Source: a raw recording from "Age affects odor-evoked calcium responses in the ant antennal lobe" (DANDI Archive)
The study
The authors image odour-evoked calcium in the antennal lobe of living clonal raider ants (Ooceraea biroi), comparing ants about two weeks old (nurse-like) with ants about two months old (forager-like). Ants receive five general odorants, two alarm pheromones or paraffin oil solvent; odours are at 3% or 48%.

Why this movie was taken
It is one of many recordings in that collection, not selected for its content. A 61-day-old worker received 48% 4-methyl-3-heptanone, an alarm pheromone, triggered from 2.4 to 7.4 s. GCaMP6s is in Orco-positive olfactory sensory neurons and reports calcium in their axons in the glomeruli. Right antennal lobe; up is lateral, right is anterior. Top row: mean of four planes 25-70 µm deep; bottom row: mean of four planes 85-130 µm deep. Left: fluorescence. Right: dF/F against the first three volumes (dark grey no change, brighter a rise, black a fall). Two-photon, 40 volumes 1.21 s apart, 0 to 47.18 s; 0.385 µm per pixel. Only 8 of 33 planes are used, so some glomeruli are missed. Planes were aligned in x and y only; depth motion and bleaching are uncorrected and can change brightness.

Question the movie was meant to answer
Does calcium in the imaged glomeruli change around the odour delivery in this older ant and, if so, where, when and for how long?

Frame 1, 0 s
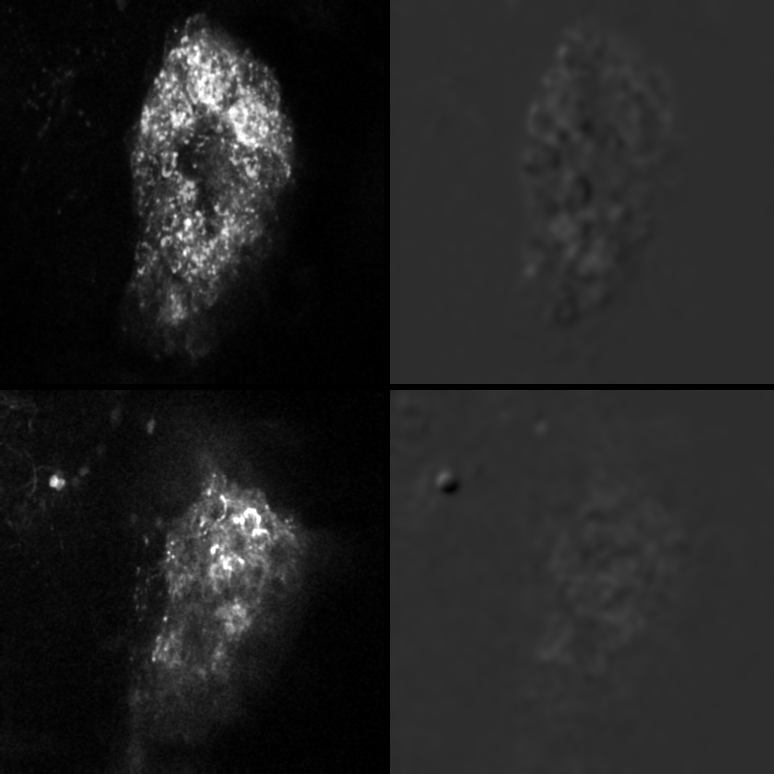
The right antennal lobe of this 61-day-old worker is where axons of antennal olfactory sensory neurons end in glomeruli, round knots of synapses with projection neurons and local interneurons. In insects generally, neurons expressing the same receptor converge on one or a few glomeruli, so an odour's identity becomes a spatial pattern of activity. Receptors paired with Orco depolarise the neuron, its spikes open calcium channels in the terminals, and GCaMP6s brightens; downstream neurons are unlabelled here. The experiment will ask which terminals respond to 4-methyl-3-heptanone, an alarm pheromone that in earlier work made these ants leave the nest and strongly activated only a few glomeruli.

No odour has been triggered yet, so the axons are at rest. Their resting fluorescence outlines packed, granular glomeruli around a dimmer centre in the shallow planes, probably core neuropil with few Orco axons, and brighter curved rims in the deeper planes, perhaps where terminals crowd glomerular edges. Bright terminals may hold more indicator rather than more calcium. The dF/F is nearly flat, with faint mottling and no glomerulus-shaped rise. The paired light and dark edges of the bright body outside the lobe indicate slight tissue movement, not calcium.

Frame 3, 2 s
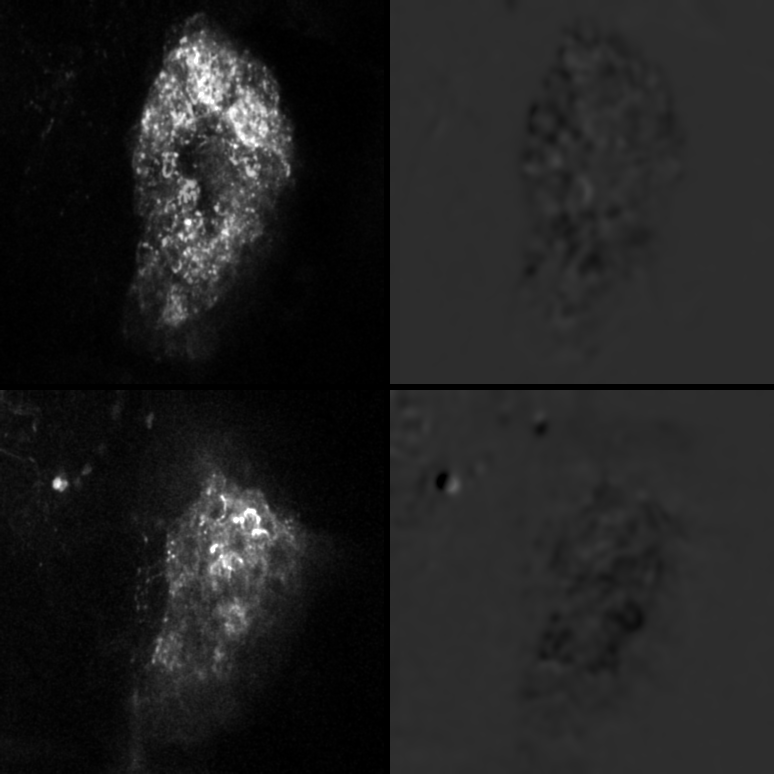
The olfactory axons show no response yet: the valve is triggered only as this third volume begins, and 4-methyl-3-heptanone must still reach the antenna, enter the sensilla and drive spikes down to the lobe. No glomerulus brightens as a unit. Instead the terminals dim slightly in patches at both depths, most clearly around medial glomeruli in the deeper planes, including one rim that was faintly brighter a second earlier.

Odour can lower terminal calcium by suppressing resting firing, or through presynaptic inhibition by local interneurons, as shown in flies. Here, though, tissue movement is likelier: the bright body outside the lobe shifts at the same moment, swapping its light and dark edges, and a small depth shift would move glomeruli partly out of the imaged planes. All three volumes so far also form the dF/F reference, so dimming in one partly mirrors brightness in the others. These fluctuations set the noise level that a real response must exceed.

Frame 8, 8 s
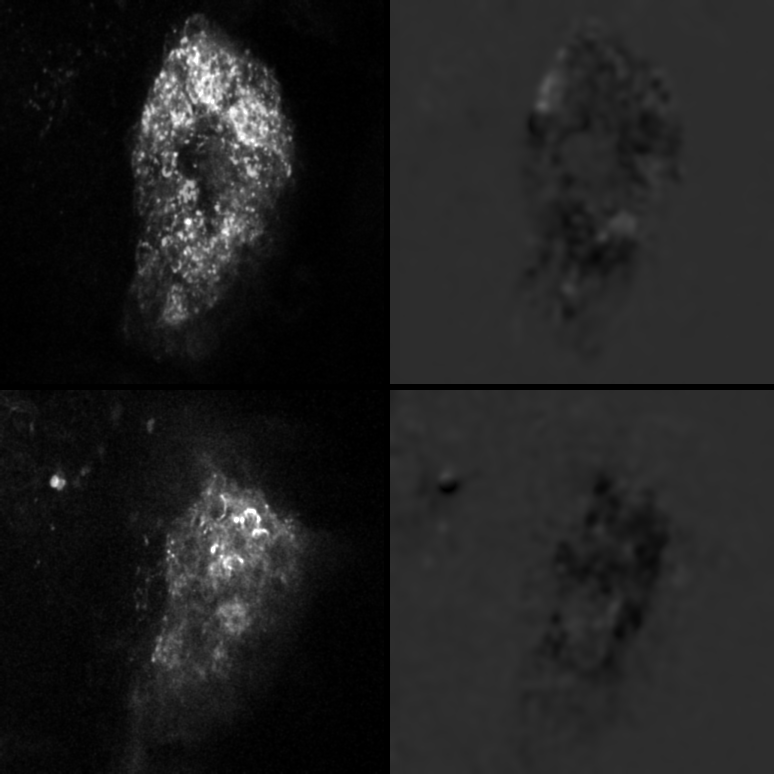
A small cluster of olfactory axon terminals probably responds to 4-methyl-3-heptanone. In the shallow planes, one patch about 8-11 µm wide on the anteromedial side of the lobe brightens about 3.6 s after the trigger, doubles to roughly 16% at 7 s and falls to about 9% by 8 s, just after the valve closes. Its compact shape and persistence over three volumes suit calcium entry into axons sharing a receptor, better than the earlier flicker does. The lag may include odour travel and GCaMP6s rise. A second patch on the posterolateral edge appears at 7 s and strengthens by 8 s. It could be a later-recruited glomerulus, but its dark neighbour suggests possible movement.

Many other terminals dim, beginning at about 5-6 s and progressively in the lateral and anterior deeper planes. GABA released by local interneurons could reduce their calcium entry, as GABA receptors shorten signals in fly olfactory terminals (PMC4994068), but bleaching or depth drift could also do this, and the body outside the lobe is still shifting. A faint medial rise in the deeper planes at 6 s does not last. In a round deeper glomerulus lying under the shallow patch, the posterior half keeps its starting brightness while its surroundings dim, too little to call yet.

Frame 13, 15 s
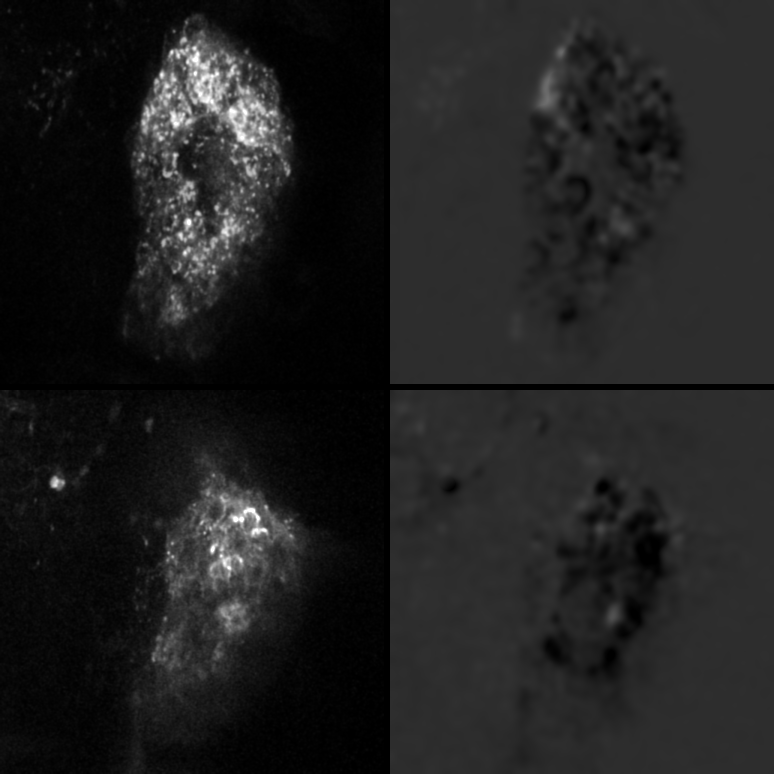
A second group of terminals probably joins the response to 4-methyl-3-heptanone, in the round glomerulus of the deeper planes that lies under the shallow patch. Its posterior half rises about 6-11% at 10-12 s, falls back at 13 s when the whole deep lobe dims, and returns to about 12% at 15 s. Alone it would be doubtful, because its anterior half darkens as a shifting glomerulus might. But the same half of this glomerulus brightens strongly to the same pheromone, and to 4-methyl-3-heptanol, in other recordings from this ant. Depth movement may be hiding a larger response here.

The shallow anteromedial terminals keep a modest rise of 4-7% well after the valve closes at 7.4 s, becoming more broken up by 15 s. They may belong to the same glomerulus or to a neighbour above it. GCaMP6s decay alone would probably be shorter; residual pheromone or prolonged firing could sustain both rises.

The posterolateral rise wavers, then reaches roughly 25-30% by 15 s, stretched along the lobe border. A sideways slide is too small to produce it. Calcium entry into an edge glomerulus is plausible, since this site also brightens, as a fuller oval, in the ant's other 4-methyl-3-heptanone recording; but its dark neighbour means tilt or depth movement is not excluded.

The remaining deeper terminals stay dim, especially anteriorly. The shallow posteromedial dimming peaks at 10 s, then lightens, which bleaching alone cannot explain; inhibition or movement could.

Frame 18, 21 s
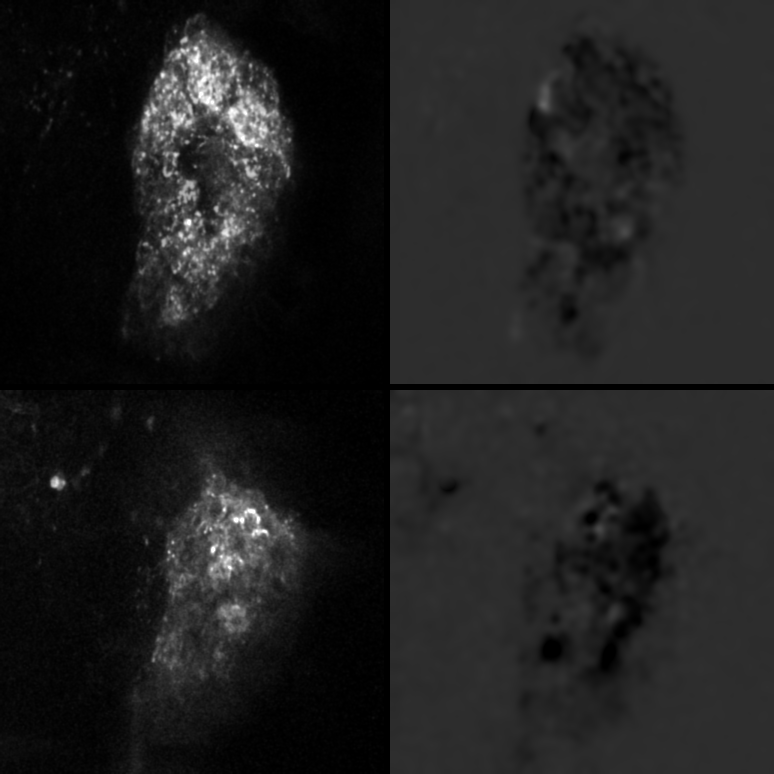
The candidate terminals fade unevenly, and not as one smooth calcium decay. The shallow anteromedial patch rises to about 9% at 16 s, nearly disappears at 17-18 s, and is a small, weak spot at 21 s, about 13 s after the valve closed. Calcium cleared once and slowly from these axons should fall more smoothly, so tissue movement probably shapes much of this late signal, although lingering 4-methyl-3-heptanone or intermittent firing remains possible. The posterior half of the round deeper glomerulus is still raised at 16 and 18 s, drops at 17 s with the rest of the deep lobe, and approaches its starting level by 19-21 s, while its surroundings are far below theirs. Probably a modest response is riding on the general dimming.

Dimming in the deeper terminals is stronger at 17 and 19 s than at 18 s, and the body outside the lobe changes its light and dark edges meanwhile. That shared rhythm favours movement over inhibition. The round deeper glomerulus also looks more ring-like, as it would if the planes cut it at a different depth, so the size of its rise cannot be trusted. The posterolateral rise falls to about half its 15 s strength and narrows to a strip along the lobe border; fading calcium and movement both fit. No new glomerulus is recruited.

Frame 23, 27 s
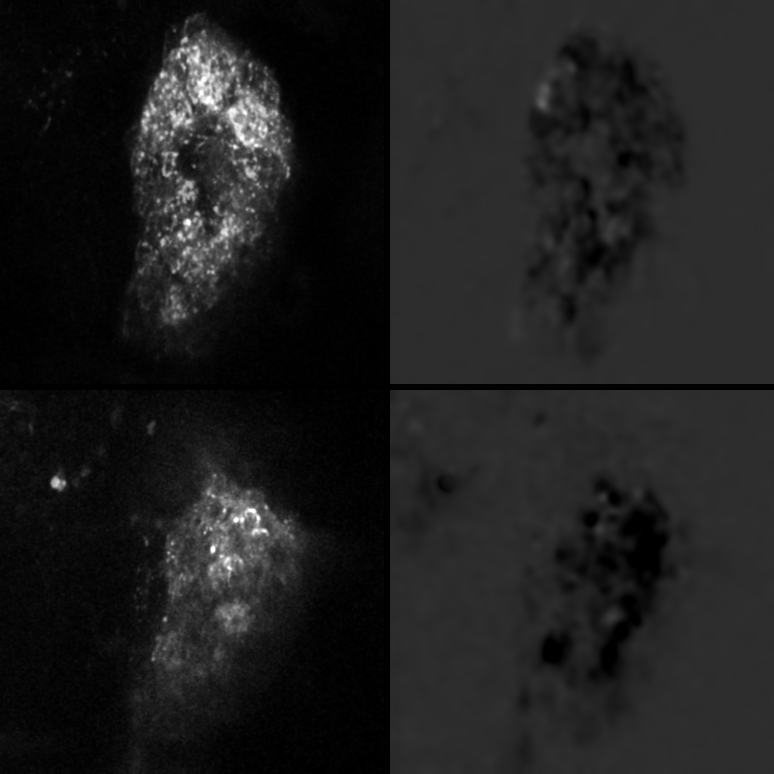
The olfactory axons show no new odour response about 15-20 s after the valve closed, and the shallow anteromedial terminals have lost their rise. Their patch passes its starting level at 22-23 s and is 4-8% below it at 24-27 s, with faint specks no stronger than the surrounding flicker, so any calcium that entered during 4-methyl-3-heptanone has probably been mostly pumped out. The posterior half of the round deeper glomerulus sits at its starting level while the rest of the deep lobe is well below, so a small remaining rise there could be masked by the general dimming.

One bright cluster of terminals beside the shallow core darkens sharply at 22 and 24 s but largely recovers at 23, 25 and 27 s. GCaMP6s would hardly fall and refill so fast, so these terminals are probably shifting in and out of the imaged planes, perhaps as haemolymph pulses or muscles move the brain.

The deeper anterior terminals stay strongly dim, and the deep lobe as a whole darkens slightly further by 25-27 s. Lasting inhibition is possible, but deepening this long after the odour better suits bleaching or slow depth drift. The posterolateral strip persists at roughly 5-11%, either a slowly fading calcium signal or a lasting change in how the planes cut the lobe border.

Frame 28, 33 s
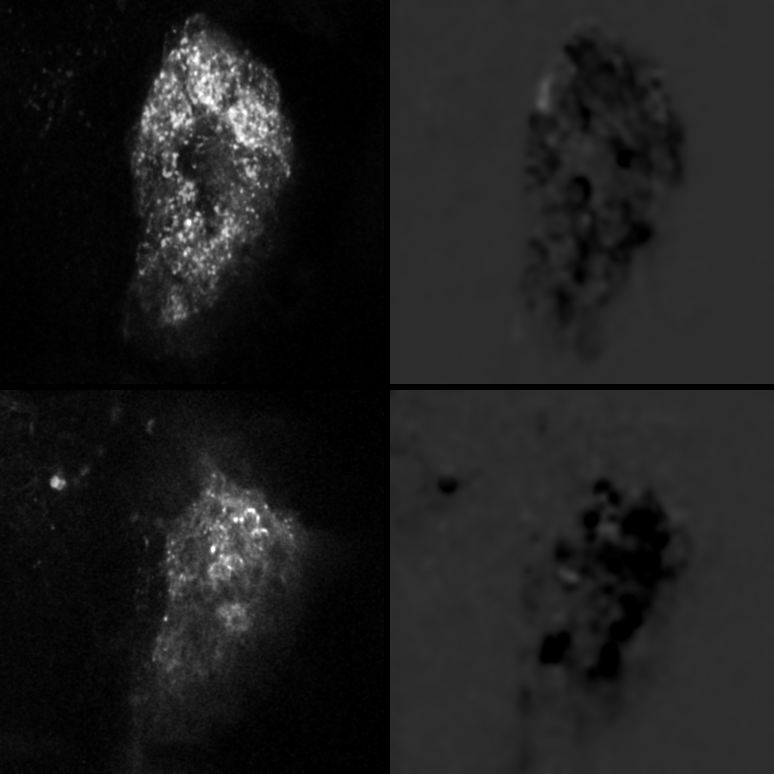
The olfactory terminals still show no new response, 20-25 s after the valve closed. The shallow anteromedial patch gives only a faint flicker at 28 s, then fades; by 31-33 s the whole patch is about 15% below its starting level. The posterior half of the round deeper glomerulus, level until 28 s, also drops by about 10% at 29-30 s. Any calcium from the 4-methyl-3-heptanone response has probably been largely cleared, although these falls could equally be bleaching or depth drift.

At 30 s the shallow medial terminals darken in sharp patches and the posterolateral strip falls to its starting level, and both largely reverse by 31 s. Such a brief change across unrelated glomeruli fits a small jerk of the brain better than synchronised inhibition. It shows that movement can modulate the strip, without showing that movement created it. A small glomerulus medial to the shallow core then gains a dark rim.

The deeper anterior terminals remain strongly dim, with the dark areas merging somewhat. The body outside the lobe also stays dim, as continued depth drift would produce; bleaching may add to it.

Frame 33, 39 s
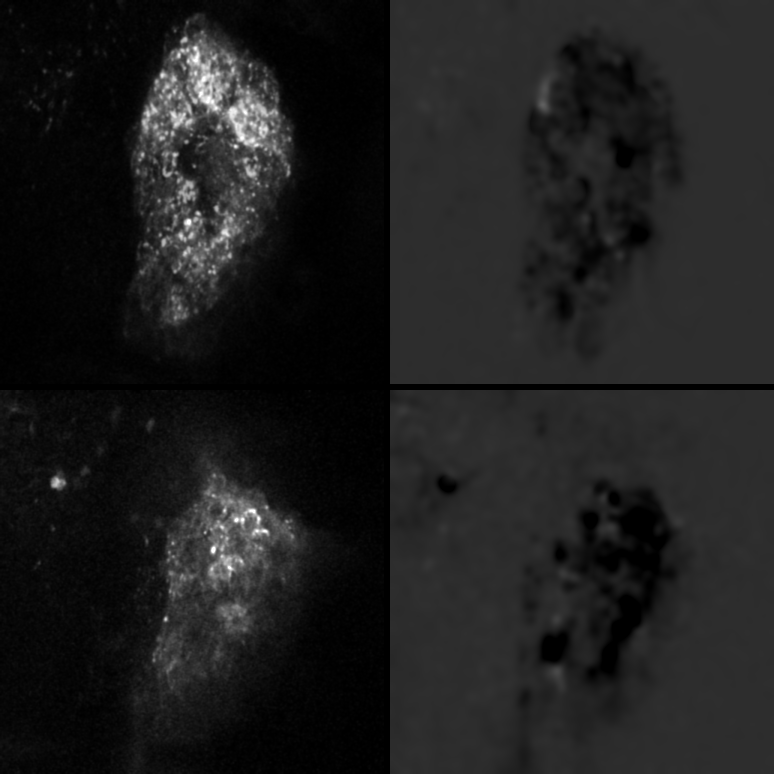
The olfactory axons stay without a new odour response 27-32 s after the valve closed. In the candidate anteromedial glomerulus, only a faint speck reappears at 34-35 s and again at 39 s, beside terminals that remain below their starting level. It is no stronger than the flicker around it and is paired with dark neighbours, so slight displacement explains it better than renewed firing.

The shallow medial terminals darken in a bar at 34-36 s. At 38 s, dark spots sharpen across much of the shallow lobe, then mostly soften within one volume, as in the jerk at 30 s.

In the deeper planes, the dark posteromedial glomerulus gains a bright medial edge from 35 s onward, a light-dark pair that suggests it has shifted sideways. The deeper anterior dimming has roughly levelled off. The brain has perhaps settled at a slightly different depth; bleaching may contribute, and lasting inhibition cannot be excluded.

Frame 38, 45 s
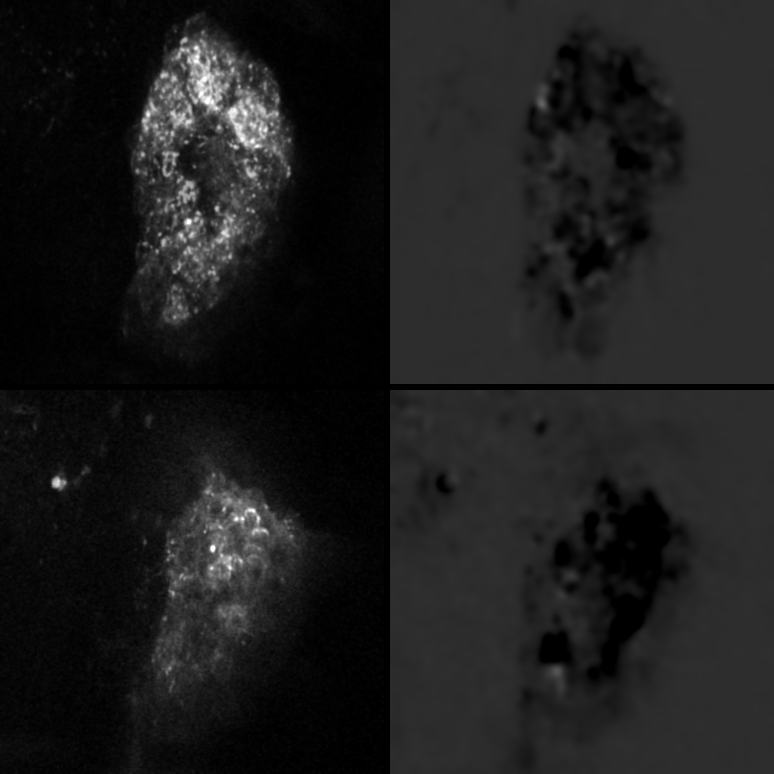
The olfactory axons still show no new odour response 32-38 s after the valve closed. No glomerulus brightens as a unit. The shallow anteromedial terminals stay 10-17% below their starting level, with only small light specks beside dark ones, and the posterior half of the round deeper glomerulus is also below its own.

The main change is in the shallow medial lobe, where a group of terminals darkens from 41 s and stays dark to 45 s, longer than the earlier jerks. Renewed inhibition so late seems unlikely. The body outside the lobe changes its light and dark edges at 44 s, so the brain has more likely shifted slightly in position. The posterolateral strip shrinks and its average returns close to the starting level; either its calcium has finally cleared or the shift has moved it partly out of the planes. The deeper posteromedial glomerulus keeps its light-dark pair, as a sideways shift would.

The deeper anterior dimming spreads a little again by 44-45 s; drift or bleaching probably continues. The early rises in the shallow anteromedial patch and the deeper glomerulus beneath it remain the best candidate responses to 4-methyl-3-heptanone in these planes, with the posterolateral edge less certain.

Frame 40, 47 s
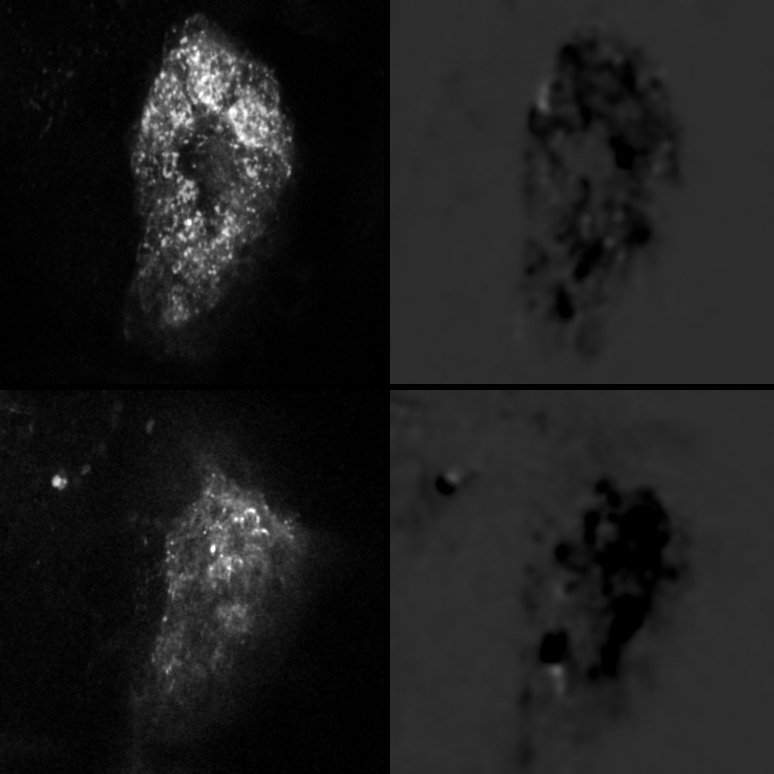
The olfactory axons end the recording with no new odour response, almost 40 s after the valve closed. The shallow anteromedial terminals show only small light specks beside dark ones, like the surrounding flicker, and average 12-15% below their starting level.

The deeper anterior dimming eases at 46 s and returns at 47 s, while the dark edge on the body outside the lobe weakens and strengthens with it. This shared change favours movement for the fluctuation, over a slower dimming to which bleaching or lasting inhibition may add. The shallow medial dark patch narrows and breaks up by 47 s, which also fits small shifts of the brain better than inhibition.

Overall, 4-methyl-3-heptanone probably raised calcium in shallow anteromedial terminals from about 6 s, peaking at 7 s and lasting unevenly to about 16 s, and in part of the round deeper glomerulus beneath them from about 10 to 18 s. The deeper rise is small here, but the same part responds strongly in other alarm-pheromone recordings from this ant. The posterolateral edge may be a further response. This sparse pattern is compatible with the earlier work, but one moving recording with unsampled planes cannot exclude other responses or show an effect of age.

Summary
Orco-positive olfactory neurons carry odour information from the antenna to glomeruli, where GCaMP6s reports calcium entering their axon terminals; neurons sharing a receptor generally converge, so odour identity becomes a spatial pattern. At 0-2 s the terminals were at rest, with only flicker. After 4-methyl-3-heptanone was triggered at 2.4 s, a compact group of shallow anteromedial terminals brightened at about 6 s, peaked near 16% at 7 s, stayed 4-9% above rest and wavered until about 16 s, so calcium probably entered axons sharing a receptor. Beneath it, the posterior half of a round deeper glomerulus rose about 6-12% in most volumes from 10 to 18 s while its surroundings dimmed. A posterolateral edge patch appeared at 7 s, reached 25-30% at 15 s and faded by about 41-45 s; it may be a response, a change of depth or both. No later response appeared up to 47 s. Most other terminals dimmed, especially the deeper anterior ones, from about 5-6 s and more strongly by 27 s. Sudden dark patches, at 30 and 38 s for example, are explained better by brain movement than by firing.

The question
The movie answers it partly. Calcium probably rose in shallow anteromedial terminals: absent at 0-2 s, the rise began about 3.6 s after the trigger, peaked at 7 s, just before the valve closed at 7.4 s, and continued unevenly to about 16 s. A second probable site is the round deeper glomerulus under it, from about 10 to 18 s (see 15 s). Its rise is weak and only half of the glomerulus shows it, so this recording alone would not be convincing; but the same half rises by about 80% to 4-methyl-3-heptanone and 50% to 4-methyl-3-heptanol in other recordings from this ant. The posterolateral rise is possible, because that site also brightens, by 40-50%, in the ant's other 4-methyl-3-heptanone recording but only slightly with 4-methyl-3-heptanol. The lasting deep fall (27, 39 and 47 s) cannot be assigned to calcium, because depth drift and bleaching are uncorrected; in the ant's other recording with the same pheromone the deep lobe fell only about 5%, against about 24% here, so it is not a fixed effect of the odour. Without a solvent trial, the other planes or matched young ants, neither odour specificity nor age can be judged.

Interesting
1. The same deep glomerulus responds weakly here but strongly in two other alarm-pheromone recordings from this ant. Its depth in the planes, adaptation or fluctuating odour delivery could cause the difference. Confidence is moderate that this glomerulus carries alarm input, low for the cause. Repeated pulses in full volumes, with a calcium-independent reference label and an odour-concentration monitor, would test this.

2. The rises outlast the odour pulse. Lingering pheromone or prolonged firing could keep alarm input active. Low to moderate confidence: movement distorts the late signal here, but the deep glomerulus stays raised for tens of seconds in the ant's other recordings. Antennal recordings beside the imaging would test this.

3. The deeper anterior terminals begin to dim around the odour and never recover. GABA from local interneurons could lower their calcium, although drift and bleaching are likelier. Low confidence for inhibition, since the fall is much smaller in the ant's other recording with this pheromone. Solvent trials in full volumes, then GABA receptor blockers, would separate these.

